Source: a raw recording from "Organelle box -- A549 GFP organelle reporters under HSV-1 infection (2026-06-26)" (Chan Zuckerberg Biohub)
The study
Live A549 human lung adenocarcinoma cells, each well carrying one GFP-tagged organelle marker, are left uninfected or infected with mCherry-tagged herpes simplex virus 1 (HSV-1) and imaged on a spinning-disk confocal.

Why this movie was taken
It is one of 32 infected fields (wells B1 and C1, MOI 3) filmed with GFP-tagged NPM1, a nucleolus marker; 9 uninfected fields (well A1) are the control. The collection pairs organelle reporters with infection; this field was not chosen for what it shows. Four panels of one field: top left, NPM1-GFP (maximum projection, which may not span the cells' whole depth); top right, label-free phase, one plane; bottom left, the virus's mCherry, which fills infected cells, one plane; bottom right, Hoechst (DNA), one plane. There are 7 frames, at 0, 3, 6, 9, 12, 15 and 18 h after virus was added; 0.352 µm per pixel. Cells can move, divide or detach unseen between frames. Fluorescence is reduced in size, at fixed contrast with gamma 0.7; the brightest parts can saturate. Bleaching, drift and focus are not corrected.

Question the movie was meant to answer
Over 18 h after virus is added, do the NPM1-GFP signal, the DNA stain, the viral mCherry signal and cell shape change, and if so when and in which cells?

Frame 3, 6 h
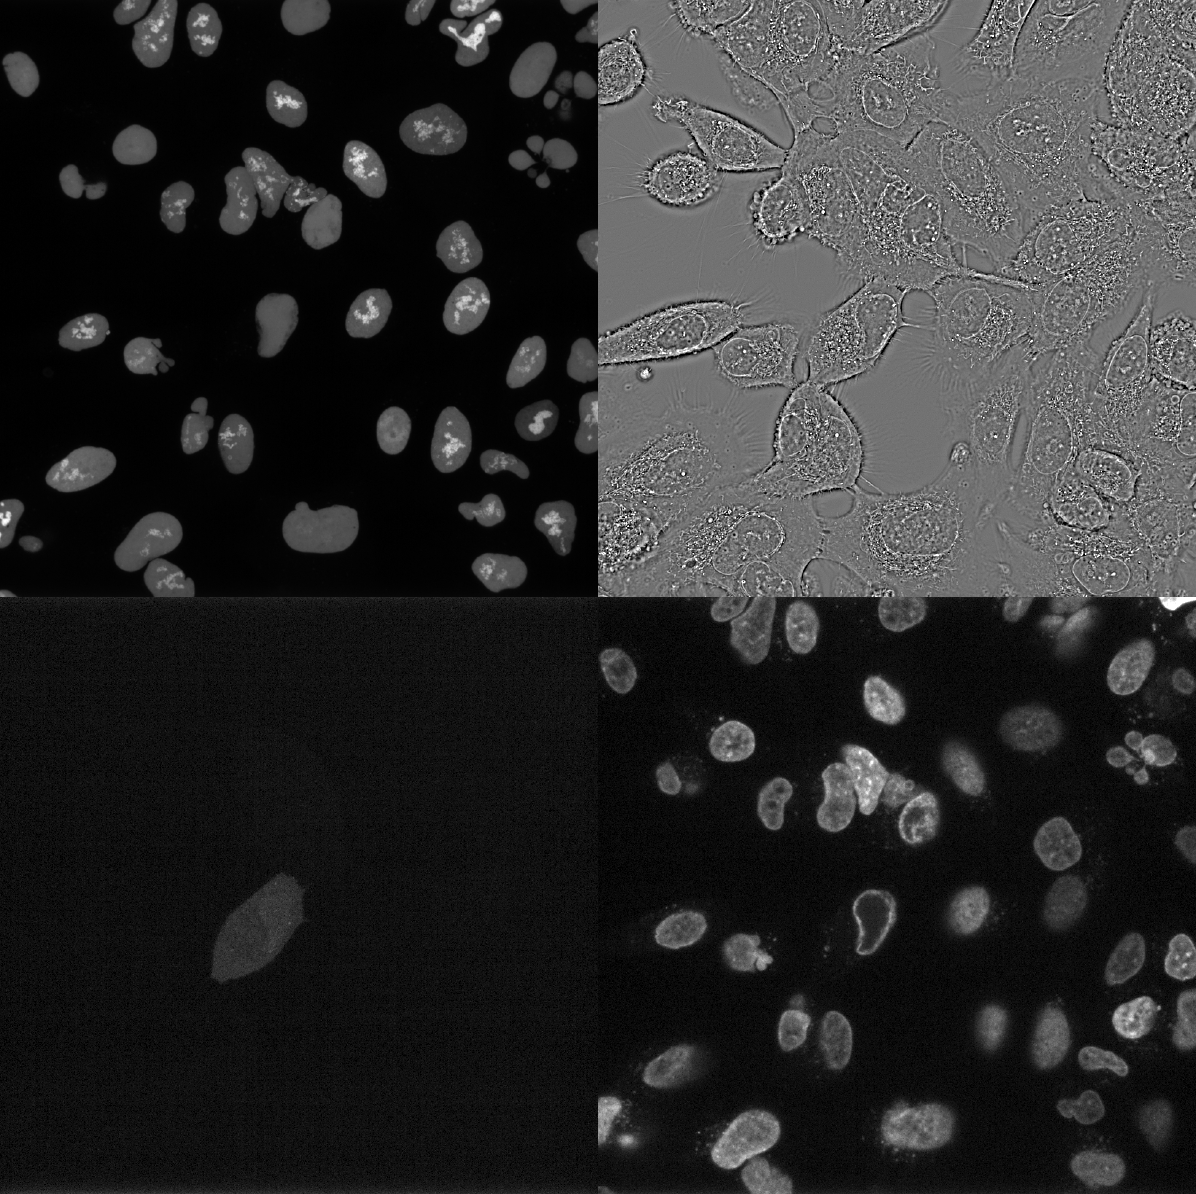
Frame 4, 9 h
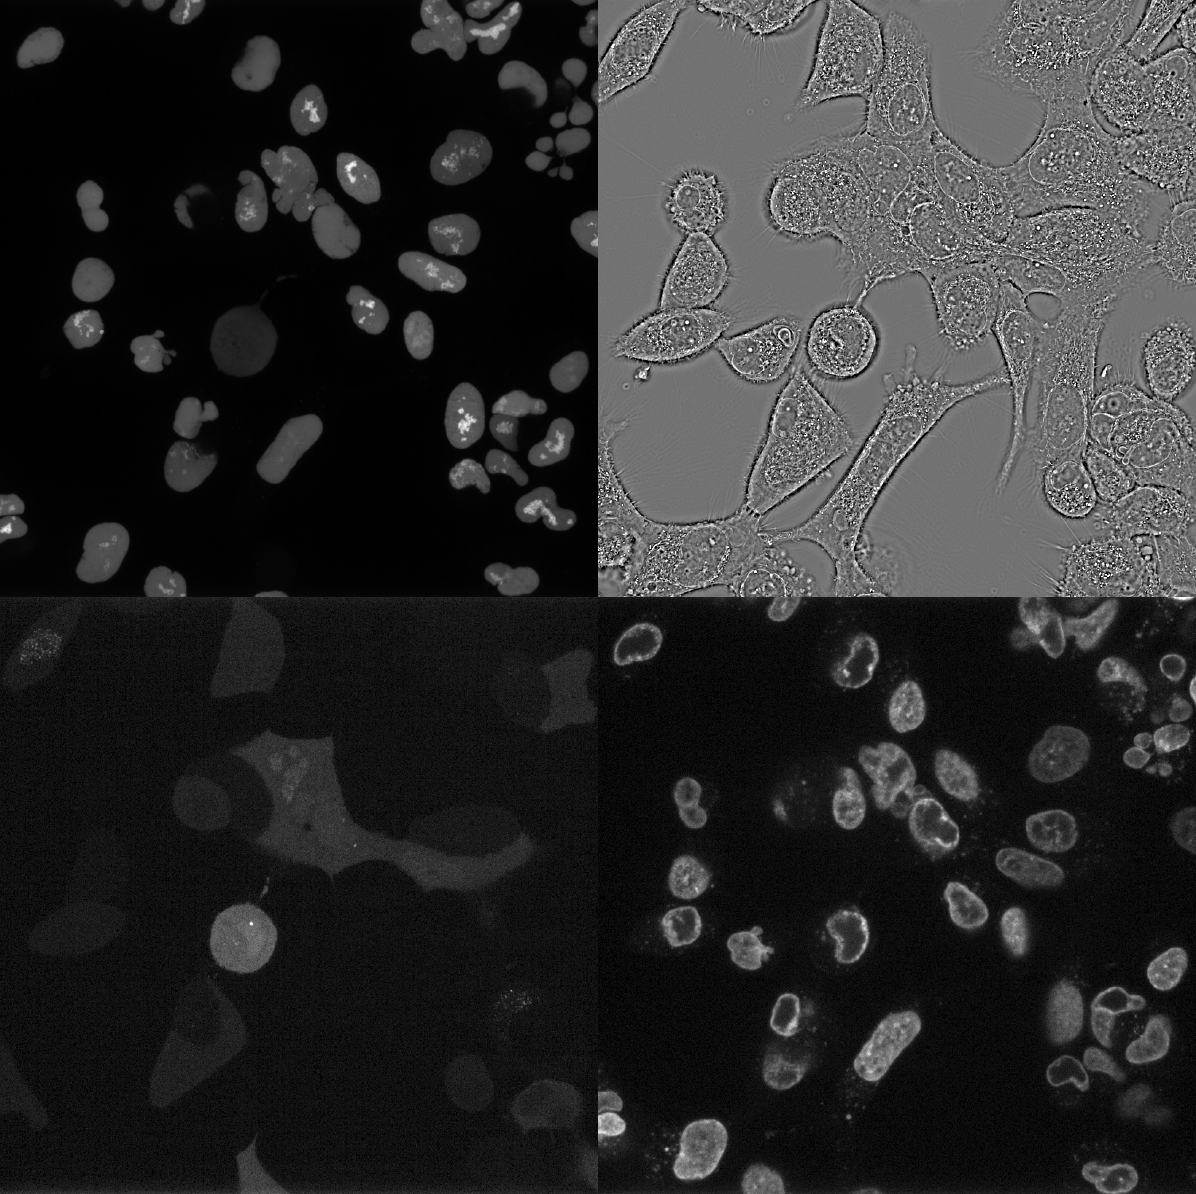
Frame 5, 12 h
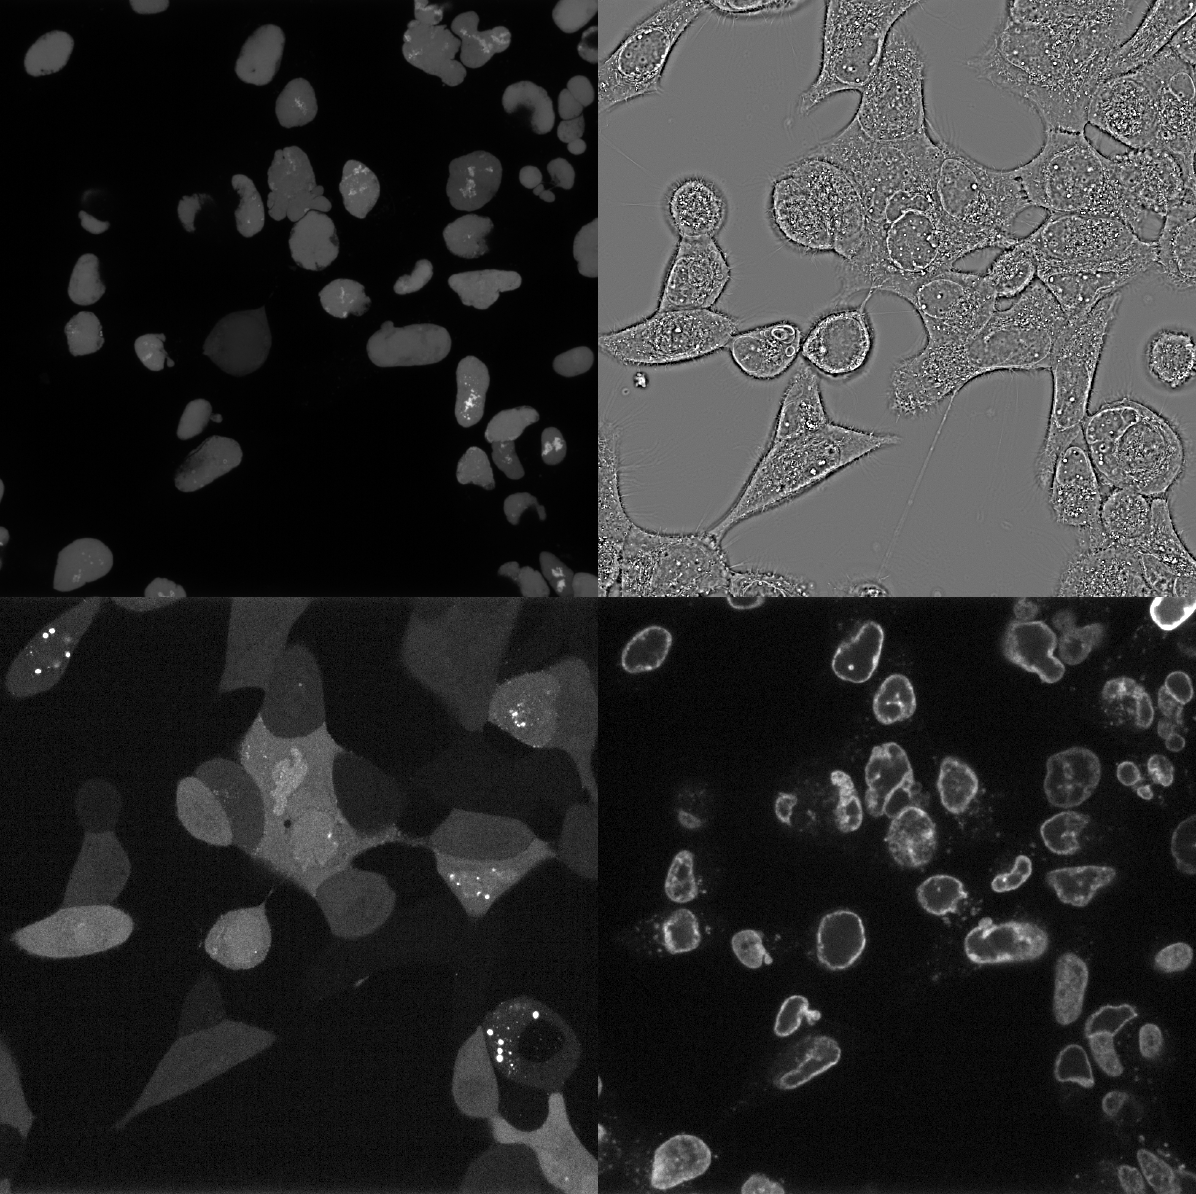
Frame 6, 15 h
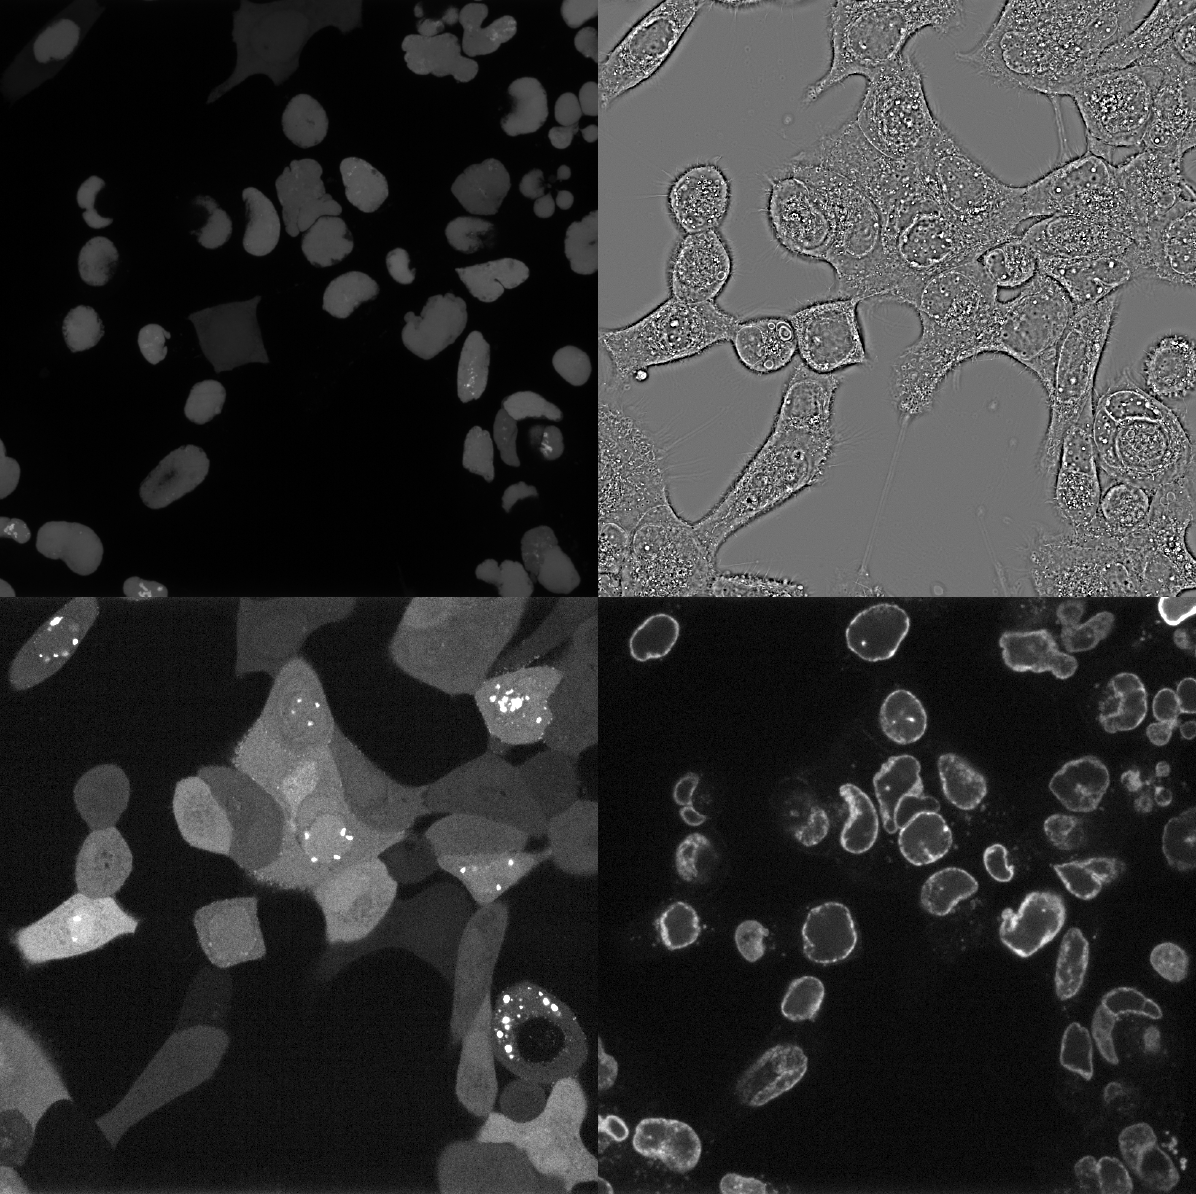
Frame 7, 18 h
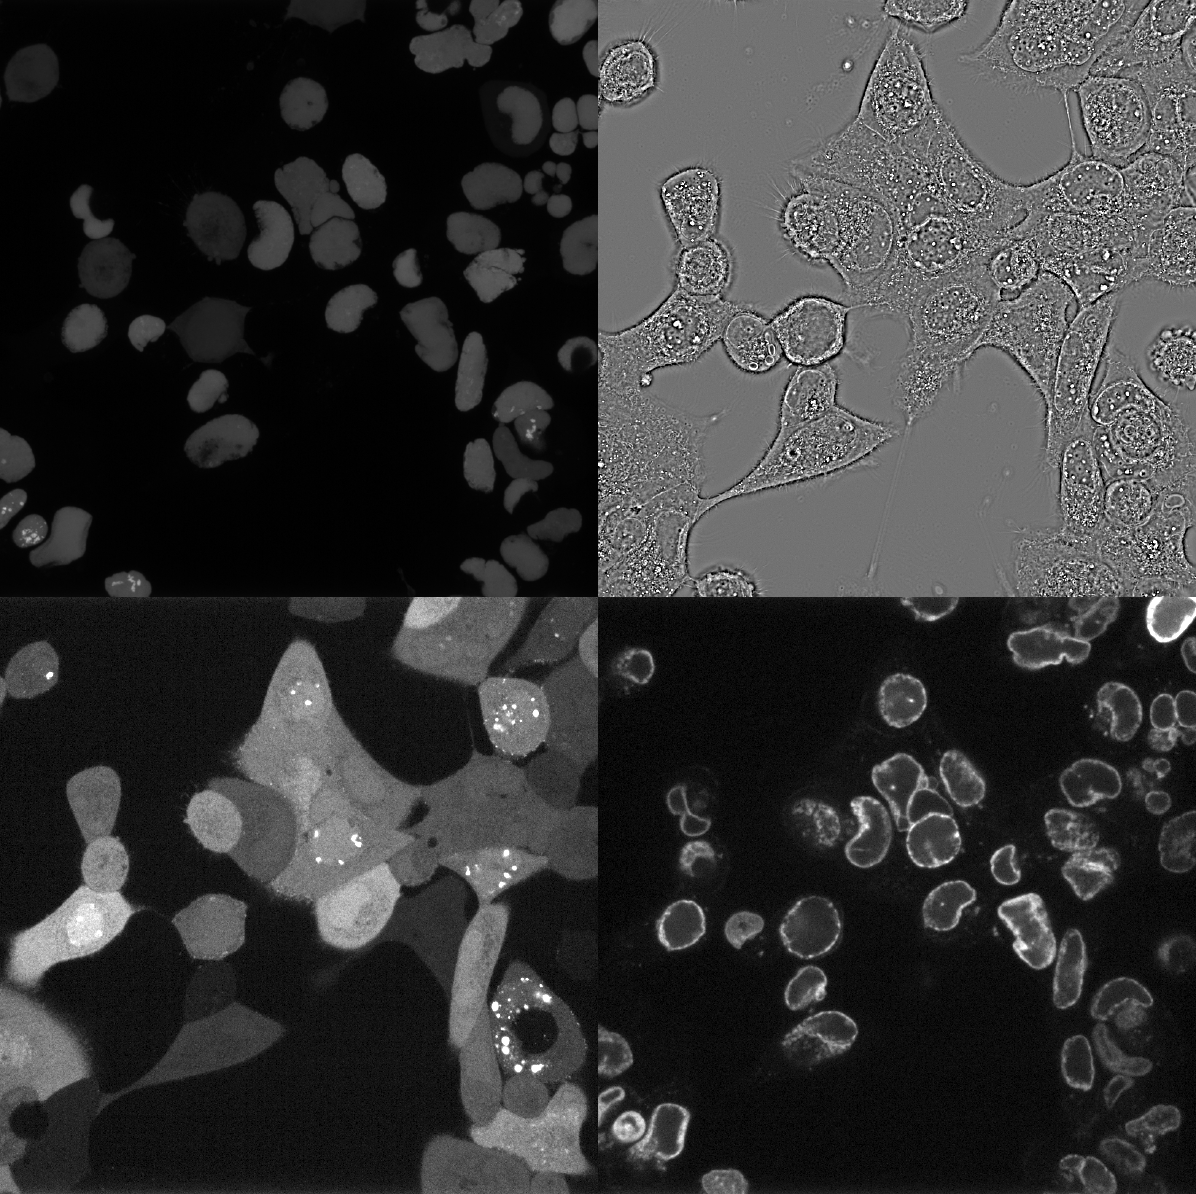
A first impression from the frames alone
Nucleolated cell apparently enclosed in an infected cell stays reporter-negative. Seen: from 12 to 18 h an mCherry-free disc holds a nucleus that keeps NPM1-rich nucleoli, while the surrounding cell has mCherry, bright puncta and nuclei or lobes pressed into crescents. Phase shows a rounded profile in about this place at 6-9 h, so the arrangement may precede strong reporter expression, although identity across frames is uncertain. Known: entosis and other cell-in-cell structures occur in epithelial cancer lines and bend the host nucleus. Inference: the inner cell could be shielded from virus, already unable to express the reporter, or infected later. It stays without reporter for at least 6 h beside a strongly positive host.

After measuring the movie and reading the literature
Virus-dark cell ringed by an infected cell
In a herpes-infected lung cell culture, one round cell with very little virus fluorescence is ringed, in the imaged plane, by an infected cell at three time points over six hours and keeps part of its nucleolus pattern, but it looks more like a slow or failing cell than a protected one.

Missing tests first: enclosure in z, viability and viral early proteins cannot be tested in these movies, and the comparison that could be run, with unringed dark cells, gives shielding no support.

HSV-1 makes this flat A549 layer contract and round up. At the lower right, one disc about 15-16 µm wide is ringed on all sides by reporter-positive cytoplasm in 3 of 3 frames from 12 to 18 h. Two crescent nuclei bend around it and phase shows concentric outlines. Its nucleus has smooth DNA and clumped NPM1, weaker by 15-18 h, while the upper host nucleus has dispersed NPM1 and peripheral DNA from 9 h. So the main observation stands. Two parts do not: the 6 h round profile is a neighbour, and the disc is only nearly dark. It holds 3-6 puncta, and the excess over its nucleus climbs from 5.7 to 16.1, just below my cut. Haze or slow expression could explain this.

Projection could matter. GFP is a maximum projection, so NPM1 may come from another depth than the disc; mCherry and Hoechst are single planes, so an open cup can look like a closed ring. Display scaling and drift do not make the ring, which is present in three frames and matched by phase.

No other infected movie of 3 has a lasting complete ring. C1_15 closes at 15 h between two cells, and B1_13 is 88% ringed at 12 h with a similar nucleus outside and positive by 15 h.

Being dark is common. Across 4 infected fields 47 of 165 scored nuclei were negative at 12 h, 22 of 158 at 15 h and 13 of 155 at 18 h. Of those scorable, 35 of 37, 17 of 18 and 12 of 12 were not ringed, and 17, 9 and 3 of them kept nucleoli. The only other fully ringed negative nucleus, the lower neighbour at 12 h, was clearly positive by 15 h. Virus was also present before any enclosure is visible. Slow infection is favoured, decline of the inner cell next; shielding is about 10%.

Nearest opened paper is PMC5505699, on entosis in adherent epithelial lines; crescent host nuclei are reviewed in PMC10907354. What remains new is the setting, one ringed reporter-dark cell in an HSV-1-positive host. The record has no paper, and my search was limited.

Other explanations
1. Open cup or partial overlap in z: about 40%, not excluded. mCherry and Hoechst are single planes. Against plain overlap: mCherry excluded through the whole disc, crescents border it. For: C1_15 makes a closed ring from two cells, and the lower neighbour at (519,505) scored fully ringed at 12 h without looking internal.
2. Vacuole with its nucleus in another plane: about 5%. Hoechst shows the nucleus in or at the edge of the disc; phase is granular.
The following concern why it is dark:
3. Ordinary slow infection: about 60%. For: base rate above; the lower neighbour, ringed and dark at 12 h (30), reached 103 and 198 at 15 and 18 h; the B1_13 cell apparently turned positive; the inner nuclear excess rises.
4. Dying or entotic inner cell that cannot express: about 25-30%. For: falling GFP and Hoechst, slightly smaller disc at 18 h. Against: no condensed or fragmented nucleus seen.
5. Shielding: about 10%. For: negative while most nuclei turn positive. Against: virus was added at 0 h, before enclosure is visible; most dark cells are unringed; puncta inside.

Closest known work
Nearest opened: PMC5505699 (passages): cell-in-cell formation by mitotic entosis in adherent human epithelial lines, inner-cell death and shrinkage followed over 20 h, hosts more often multinucleate. Same: adherent epithelial setting, inner round cell, host with more than one nucleus. Differs: no virus; A549 gave no hit in the search of that paper; no mitosis is seen here.
PMC10907354 (opened, passages): review; crescent outer nucleus and entotic vacuole as signs, staged inner-cell decline. 'virus' and 'viral' gave no passage.
PMC9102690 (opened, word search): entosis review; no match for virus, herpes or A549.
PMC7247839 (opened, word search): liver cell-in-cell review; virus only in references.
PMC5349579 (abstract only): NK cells inside hepatic stellate cells in HBV cirrhosis; heterotypic.
PMC3019417 (abstract only): HSV-1 redistributes B23/NPM1.
Left as new: one reporter-dark cell ringed by an HSV-1-positive cell, not found in this limited title-and-abstract search.

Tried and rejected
Dark-hole search finds this site at 12, 15 and 18 h but also nucleus-free gaps, so it gives no rate. Half-maximum area leaked at 18 h; radial values used instead. The 18 h corner disc (30,524), previously counted as a second case, was downgraded: 77% of rays at its nucleus, cut by the image edge. The ring score uses nuclear centroids and misses merged nuclei: the main inner nucleus is not listed at 18 h, and the C1_15 ring at 15 h was missed although a check found it closed at the disc centre, so ringed counts are minima. Low-solidity nuclei rise in infected fields but include lobed and merged ones. Inner GFP areas in a check merged with neighbours at some frames and were not used. No literature searches remain.

